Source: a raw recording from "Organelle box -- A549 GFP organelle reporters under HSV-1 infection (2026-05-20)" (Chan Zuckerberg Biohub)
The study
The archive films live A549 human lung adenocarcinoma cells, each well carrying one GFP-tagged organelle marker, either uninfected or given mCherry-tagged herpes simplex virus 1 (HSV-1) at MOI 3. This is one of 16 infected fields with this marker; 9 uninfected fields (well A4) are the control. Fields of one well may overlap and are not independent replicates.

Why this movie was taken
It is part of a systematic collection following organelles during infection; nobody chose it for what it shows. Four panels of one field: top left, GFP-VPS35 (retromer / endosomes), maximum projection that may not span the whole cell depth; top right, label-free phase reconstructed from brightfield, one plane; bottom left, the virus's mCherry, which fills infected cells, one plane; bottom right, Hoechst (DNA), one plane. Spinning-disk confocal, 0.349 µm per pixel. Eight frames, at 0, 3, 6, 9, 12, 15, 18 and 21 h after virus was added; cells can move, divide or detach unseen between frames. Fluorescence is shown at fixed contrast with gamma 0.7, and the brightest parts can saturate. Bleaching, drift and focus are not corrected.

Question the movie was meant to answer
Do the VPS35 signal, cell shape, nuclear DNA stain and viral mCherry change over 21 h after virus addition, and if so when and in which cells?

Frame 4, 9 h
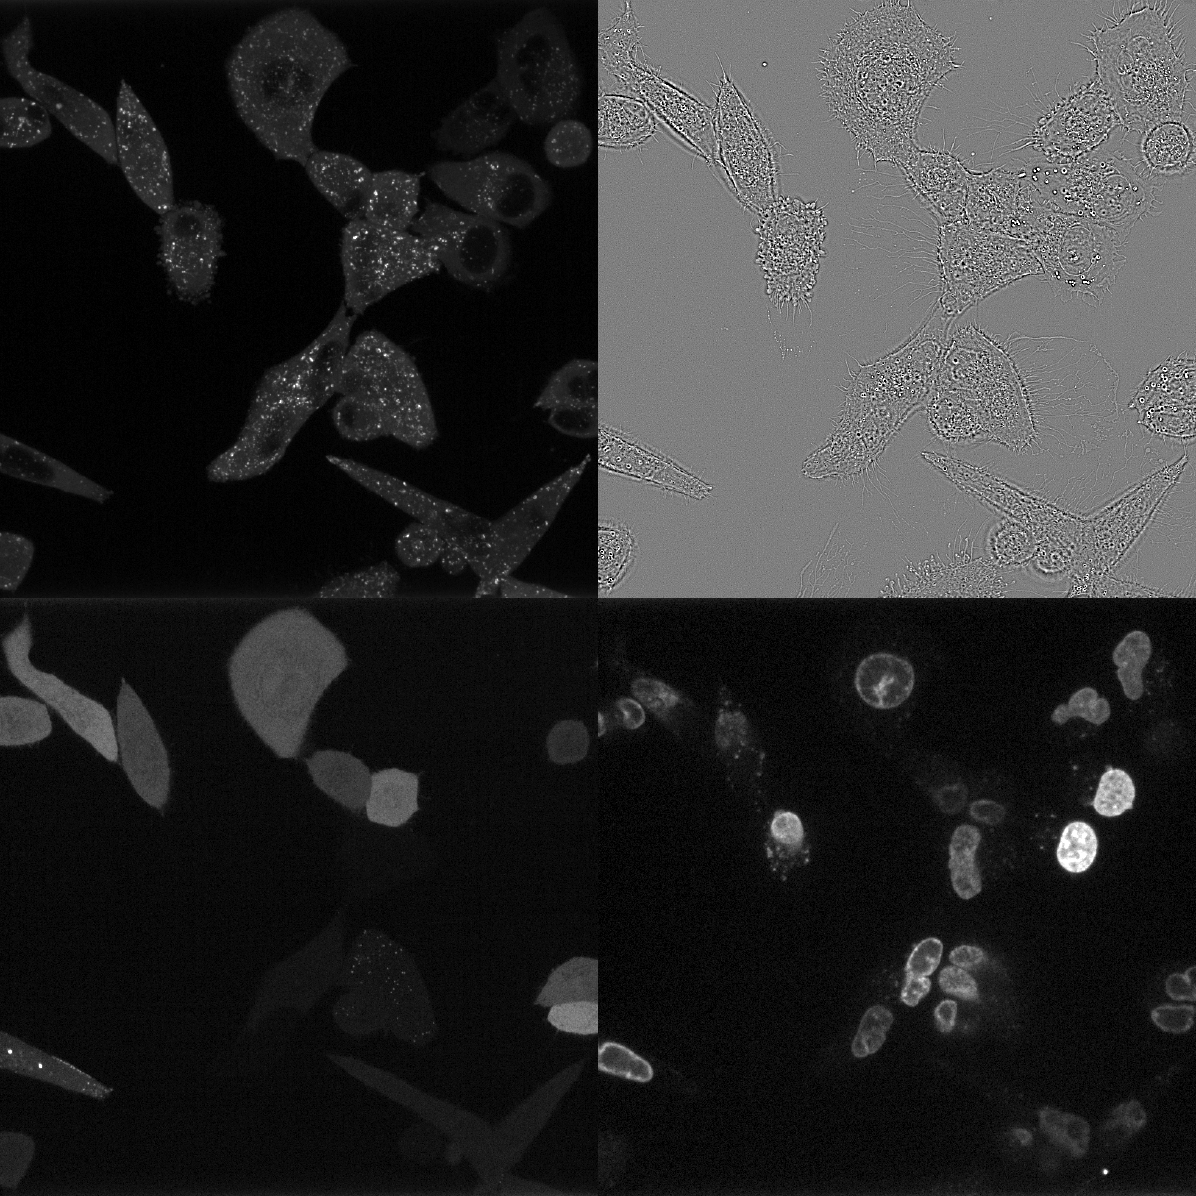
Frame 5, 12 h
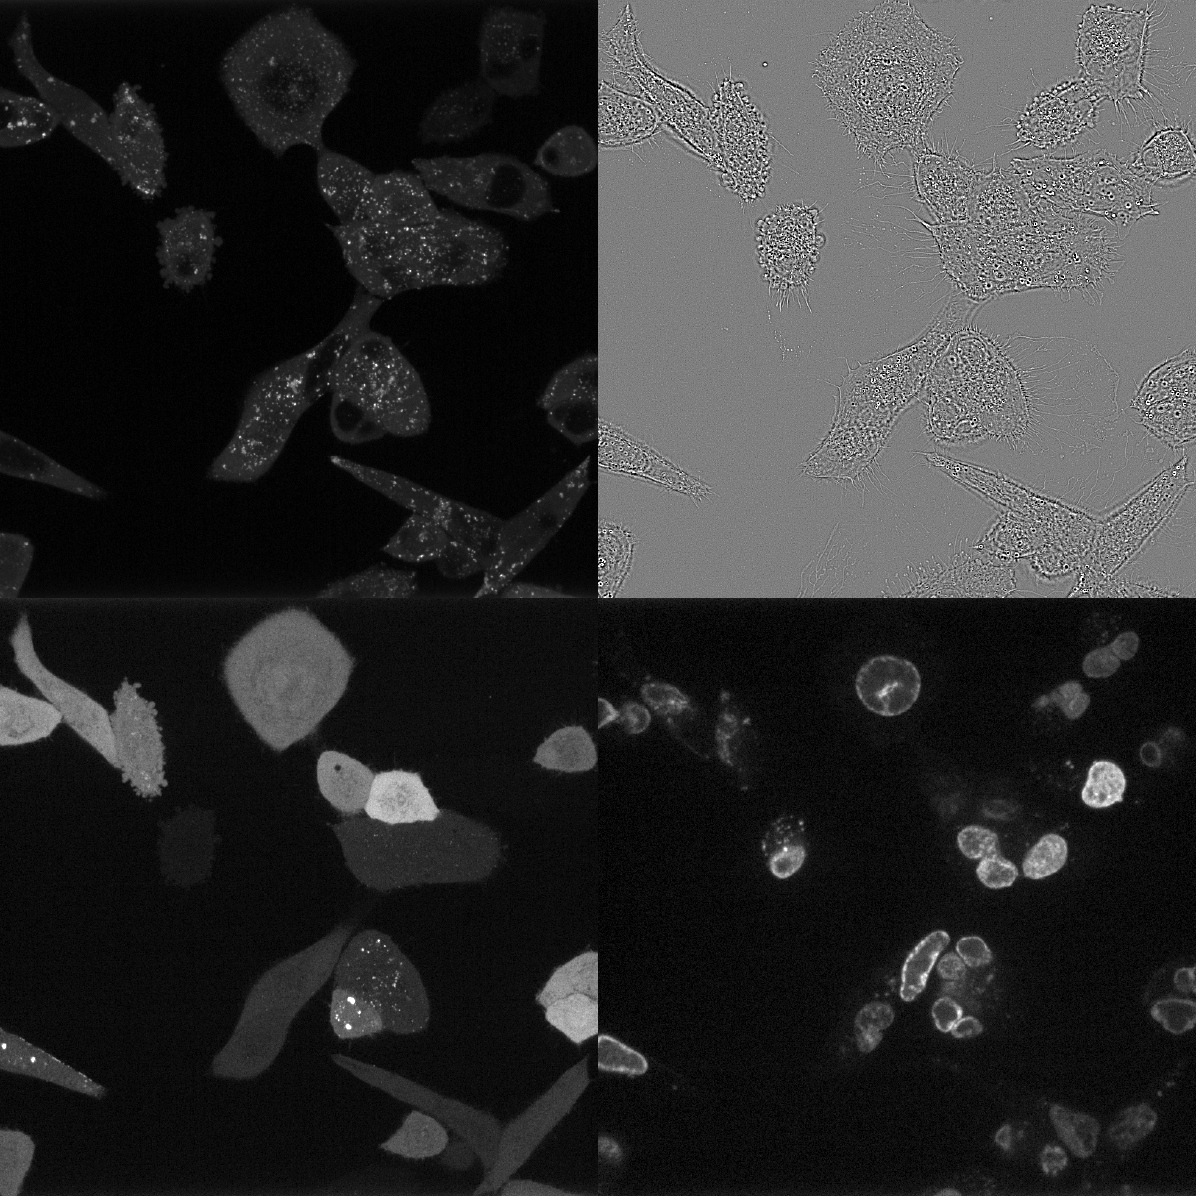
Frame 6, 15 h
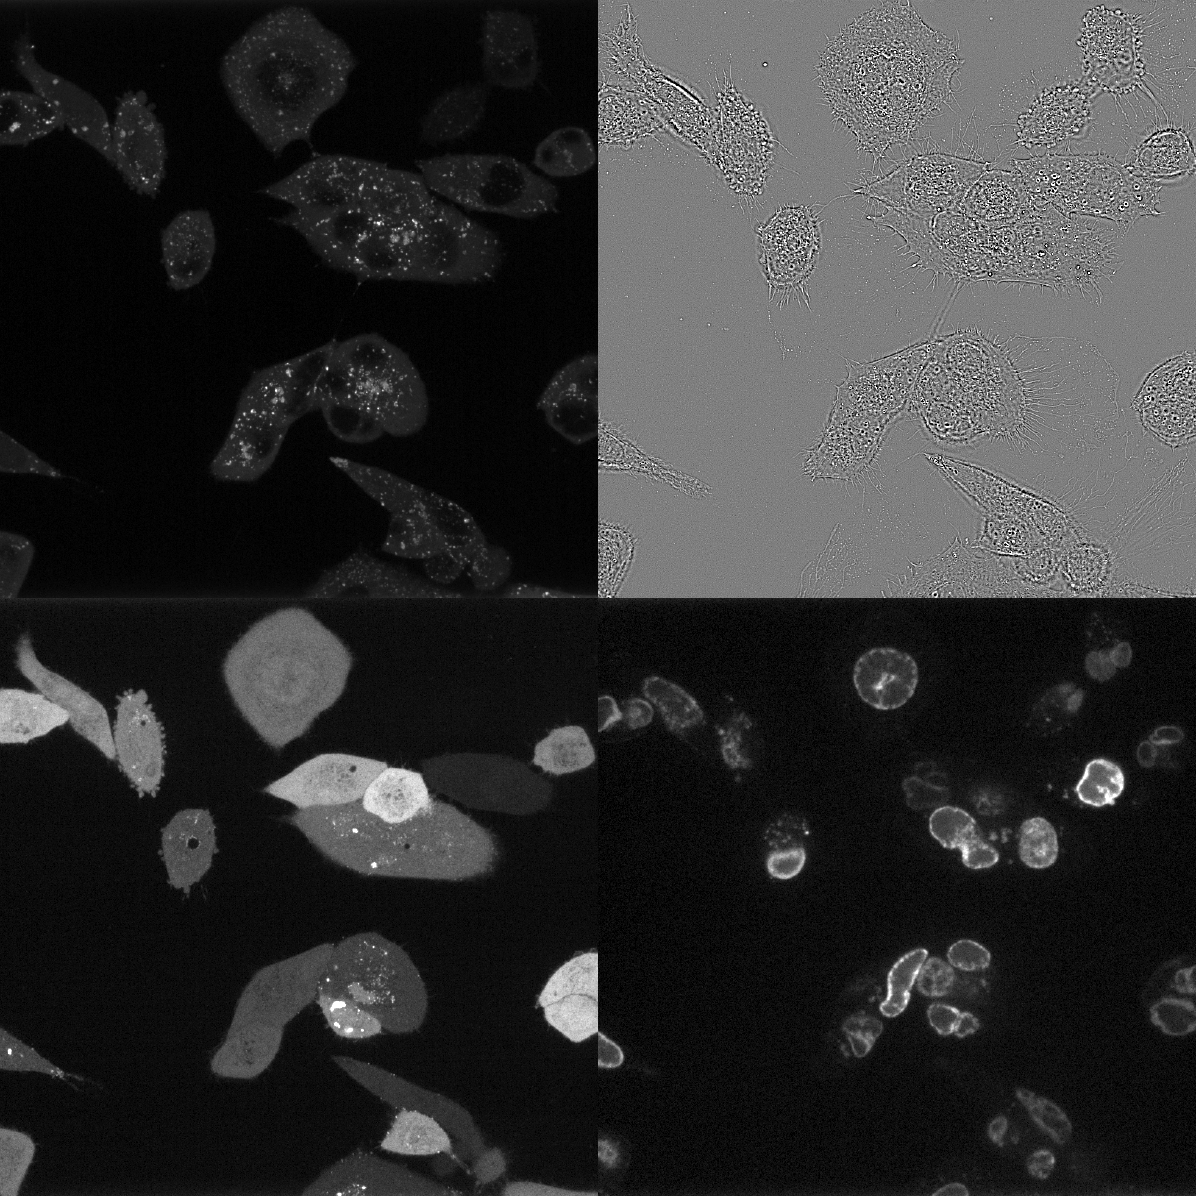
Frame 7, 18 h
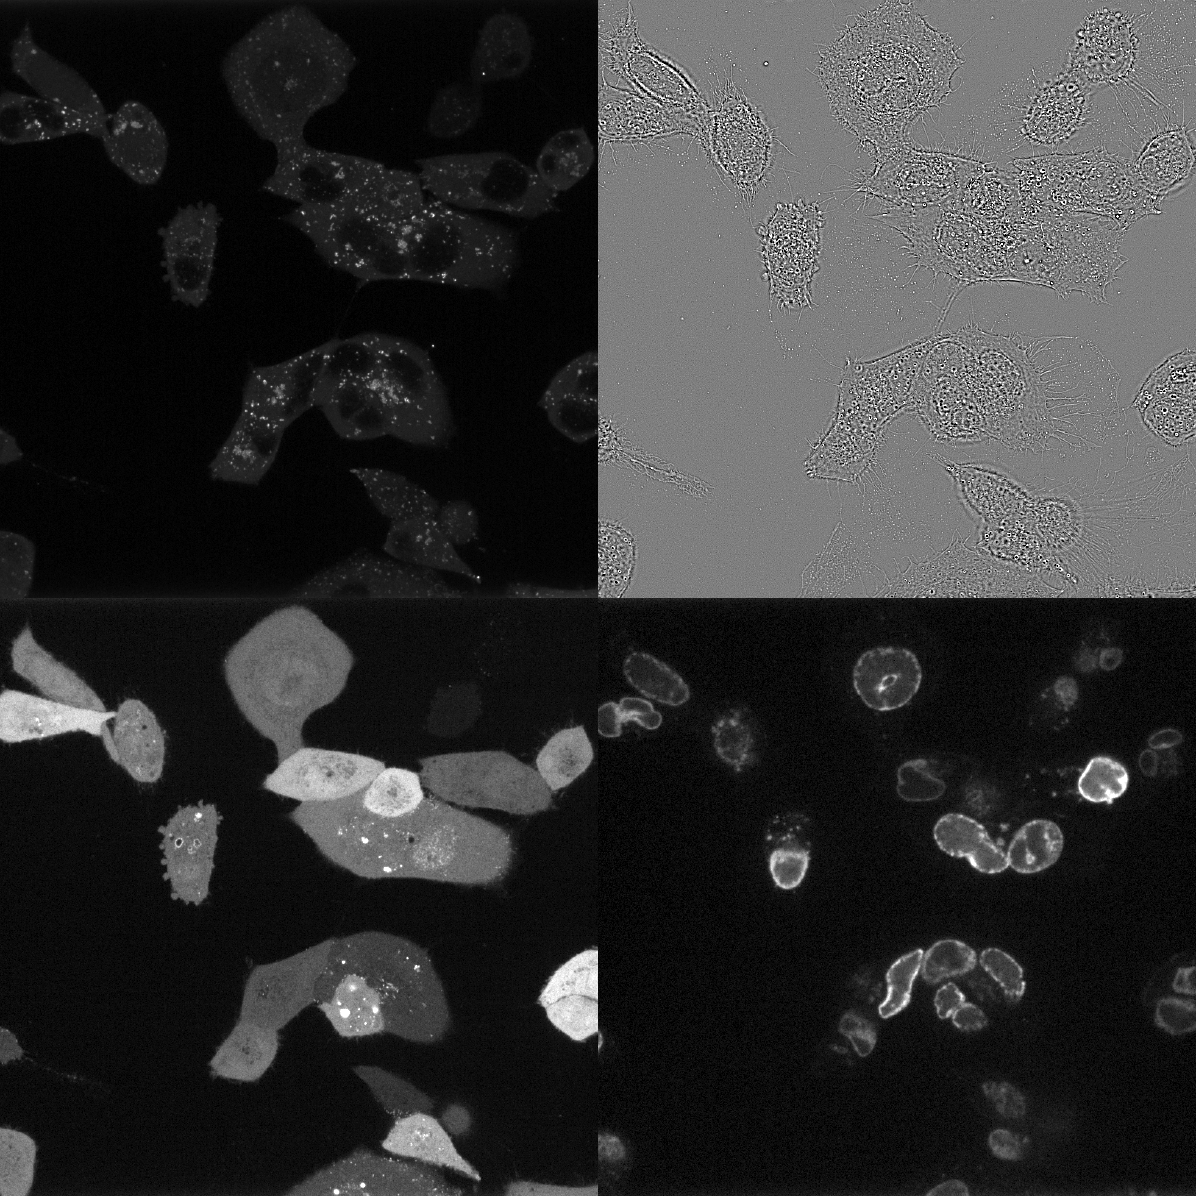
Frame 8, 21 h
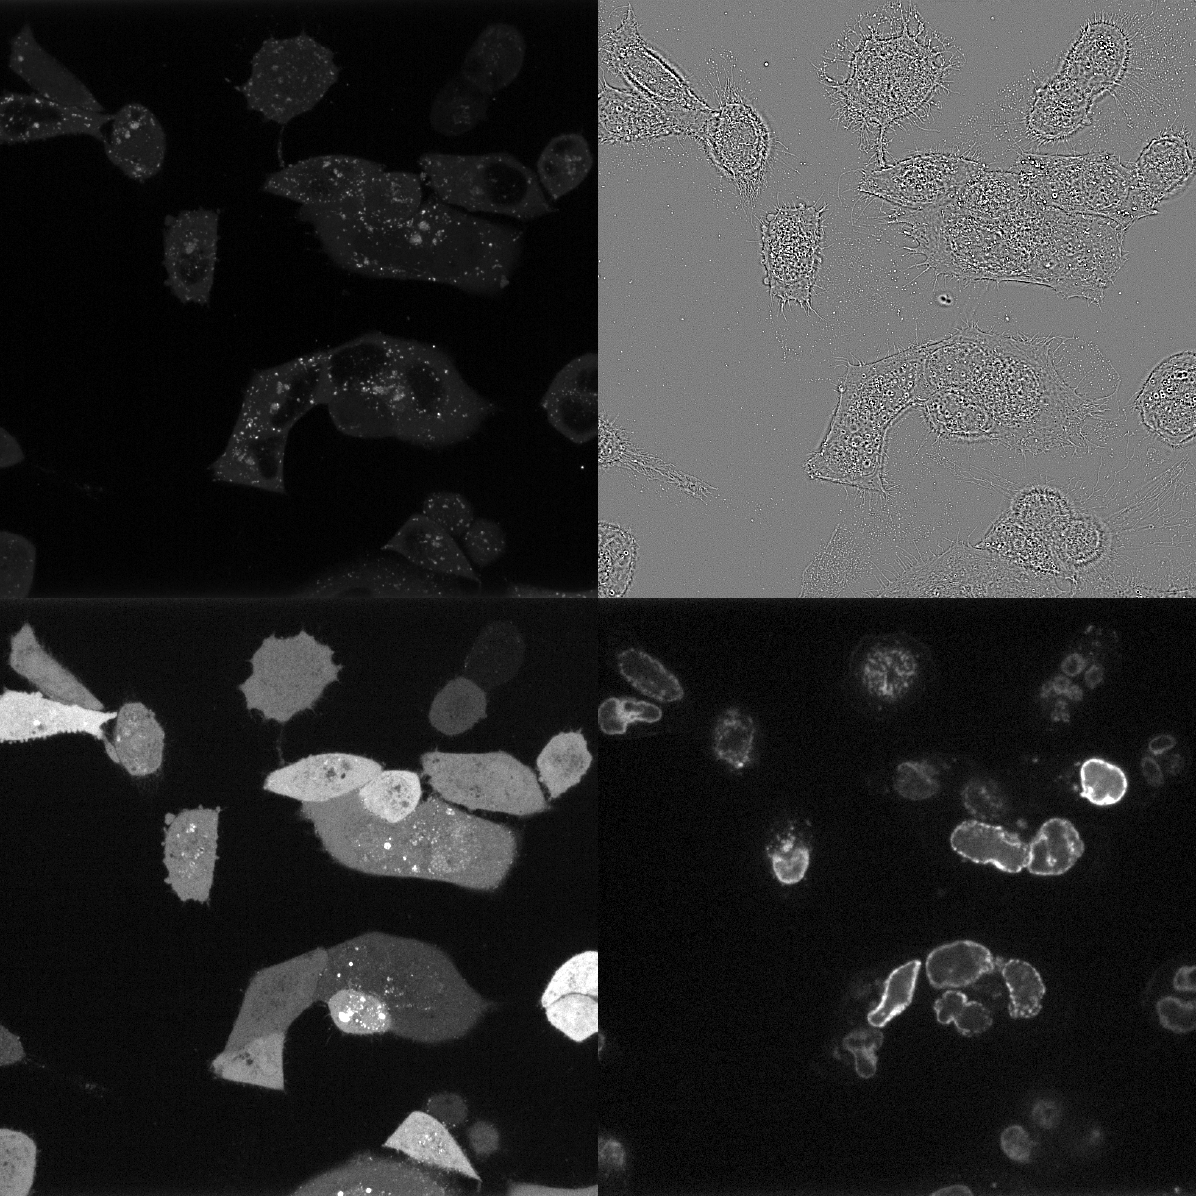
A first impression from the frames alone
Probable cell fusion, reported by Hoechst passing from one nucleus to the other. At 9 h the two cells differ; from 12 h mCherry and VPS35 haze run across both nuclei without a border. The earlier notes record the bright nucleus losing about half its Hoechst while the other nearly doubled, with a separate bright nucleus not dimming. HSV-1 glycoproteins can fuse cells in other work. Fusion is probable but its moment was missed between frames. Reciprocal dye change adds evidence beyond matched mCherry, and unequal native Hoechst load may serve as an accidental fusion reporter.

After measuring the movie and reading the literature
Infected lung cells merge, sharing nuclear dye
Between 9 and 12 hours after herpes virus was added, two neighbouring lung cells probably became one: the border between them disappeared, viral red protein filled both, and the DNA dye, over three times stronger in one nucleus, evened out while a nearby unmerged cell kept its dye; all these signs together were seen in one event.

What could not be tested comes first. There is no membrane marker, no Hoechst Z-stack, no imaging between 9 and 12 h and no fusion blockade. The dye balance, which could be tested, did not close: the two nuclei together lost 24% of their Hoechst across the step.

Even so, one pair of A549 cells very probably fused. At 9 h they are two cells. The central one has just begun to show viral mCherry (0.0175), its neighbour is at background (0.0098), and phase and VPS35 show a border. At 12 h mCherry is even across both (log2 difference 0.14, against 2.04 and 2.65 across two true junctions), VPS35 haze has levelled and no border is seen. A slight mCherry slope, 0.18-0.21, remains to 21 h, against 0.68-1.13 across junctions.

The bright nucleus lost 54% of its integrated Hoechst and the dim one gained 81%; a separate bright nucleus in the same plane went from 887 to 912. Large falls are common among bright nuclei (12 of 53 infected steps), so the fall alone means little. A rise of this size was seen in 1 of 187 infected and 1 of 208 uninfected steps. Saturation, one focal plane and a small loss of sharpness could distort the amounts, and the VPS35 maximum projection could hide a border by overlap. Gamma and fixed contrast do not make a step vanish, and the mCherry panel is a single plane. These limits could produce part of the Hoechst change, but hardly all channels at once.

Other fields give partial support. In B4_12 two cells with different mCherry became one even cell, but no nucleus gained Hoechst. In B4_0 nuclear means of 0.126 and 0.348 became 0.191 and 0.185 in one cell, but integrated values fell and mCherry was absent beforehand. The full set of signs is thus 1 event in 4 infected fields of one well. None was noticed in two uninfected fields, where VPS35 borders are often hard to see.

As a fusion reporter, dye change alone failed: a blind screen flagged 15 of 422 infected and 5 of 264 uninfected pairs, and it missed B4_0. It adds evidence only beside a vanished mCherry step.

The cause is untested. HSV-1 fusion is known; the nearest opened paper says it is rare without drug or syncytial mutations. The record reports none of this and does not name the strain. What is left as new is a live A549 example with dye levelling, which a limited search did not find in print.

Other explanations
1. Overlapping or tightly apposed cells (about 0.05). For: mCherry is one plane; a slope of 0.14-0.21 log2 remains. Against: measured junctions with two neighbours keep 0.68-2.65 log2 steps, and VPS35 levelled too.
2. Focus, saturation or chromatin change explains the Hoechst shift, without transfer (about 0.25 for the Hoechst part alone). For: single plane; sum -24%; bright nuclei often drop (12 of 53 infected steps); B's edge sharpness fell 11% (0.245 to 0.217) and T's 4%. Against: opposite-sign change in C, rare in itself; T steady before and after its own infection.
3. Identity error, another cell entering (about 0.02). B's size (2080 to 1831 px) and texture look continuous.
4. Dye leaking between separate cells through medium (about 0.02). T keeps its dye beside dim cells.
5. Fusion not caused by virus, or failed division (about 0.1). No division seen in the pair, and partners differ in Hoechst and mCherry. Cause was not tested and the uninfected comparison is weak.

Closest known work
- PMC5962101 (opened in passages), nearest: HSV-1 fusion depends on PTP1B. Same: fusion of HSV-1-infected cells by viral glycoproteins. It says cell fusion rarely occurs in HSV-1 infections; syncytia came with salubrinal or gB, gK, UL20 or UL24 changes. Differs: the passages read describe fixed cells scored by ZO-1 and DAPI, no live dye exchange. Left as new: a live A549 example with unequal Hoechst levelling.
- PMC12499918 (opened in passages): HSV-1 evolves syncytial variants in Vero cells. Differs: no dye transfer seen in the passages read.
- PMC10892784 (not opened): hyperfusogenic gB of strain ANG.
- PMC13556964 (not opened): review of syncytium-forming HSV-1.
- Five searches for Hoechst movement between nuclei or cells showed nothing on it in the titles and openings. Levelling of a reversible DNA dye in shared cytoplasm is expected from established knowledge.

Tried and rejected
Blind screen for paired opposite Hoechst changes: found the main pair but 15 hits in 422 infected and 5 in 264 uninfected pairs, not clearly different. Eight hits, including all five uninfected, were inspected: tracking swaps, focus, edge or dying nuclei, none a convincing merger. The screen missed the B4_0 event. Dye change alone is rejected as a specific reporter.
Conservation of summed Hoechst: failed (-24%).
First junction test at 12 h gave -1.48 because one sample point lay outside the cell; repeated with a grid inside it, 0.14.
First B4_0 segmentation mixed the two nuclei; replaced by boxes at two thresholds.
B4_7: mCherry 0.022 fading to background at 6 h, even at 9 h; possible only.
Lower cluster of the main movie: mCherry steps persist; not counted as fusion.
Uninfected borders viewed enlarged in VPS35 at 6-15 h: many borders are hard to see even there, so loss of a VPS35 border alone is weak evidence.

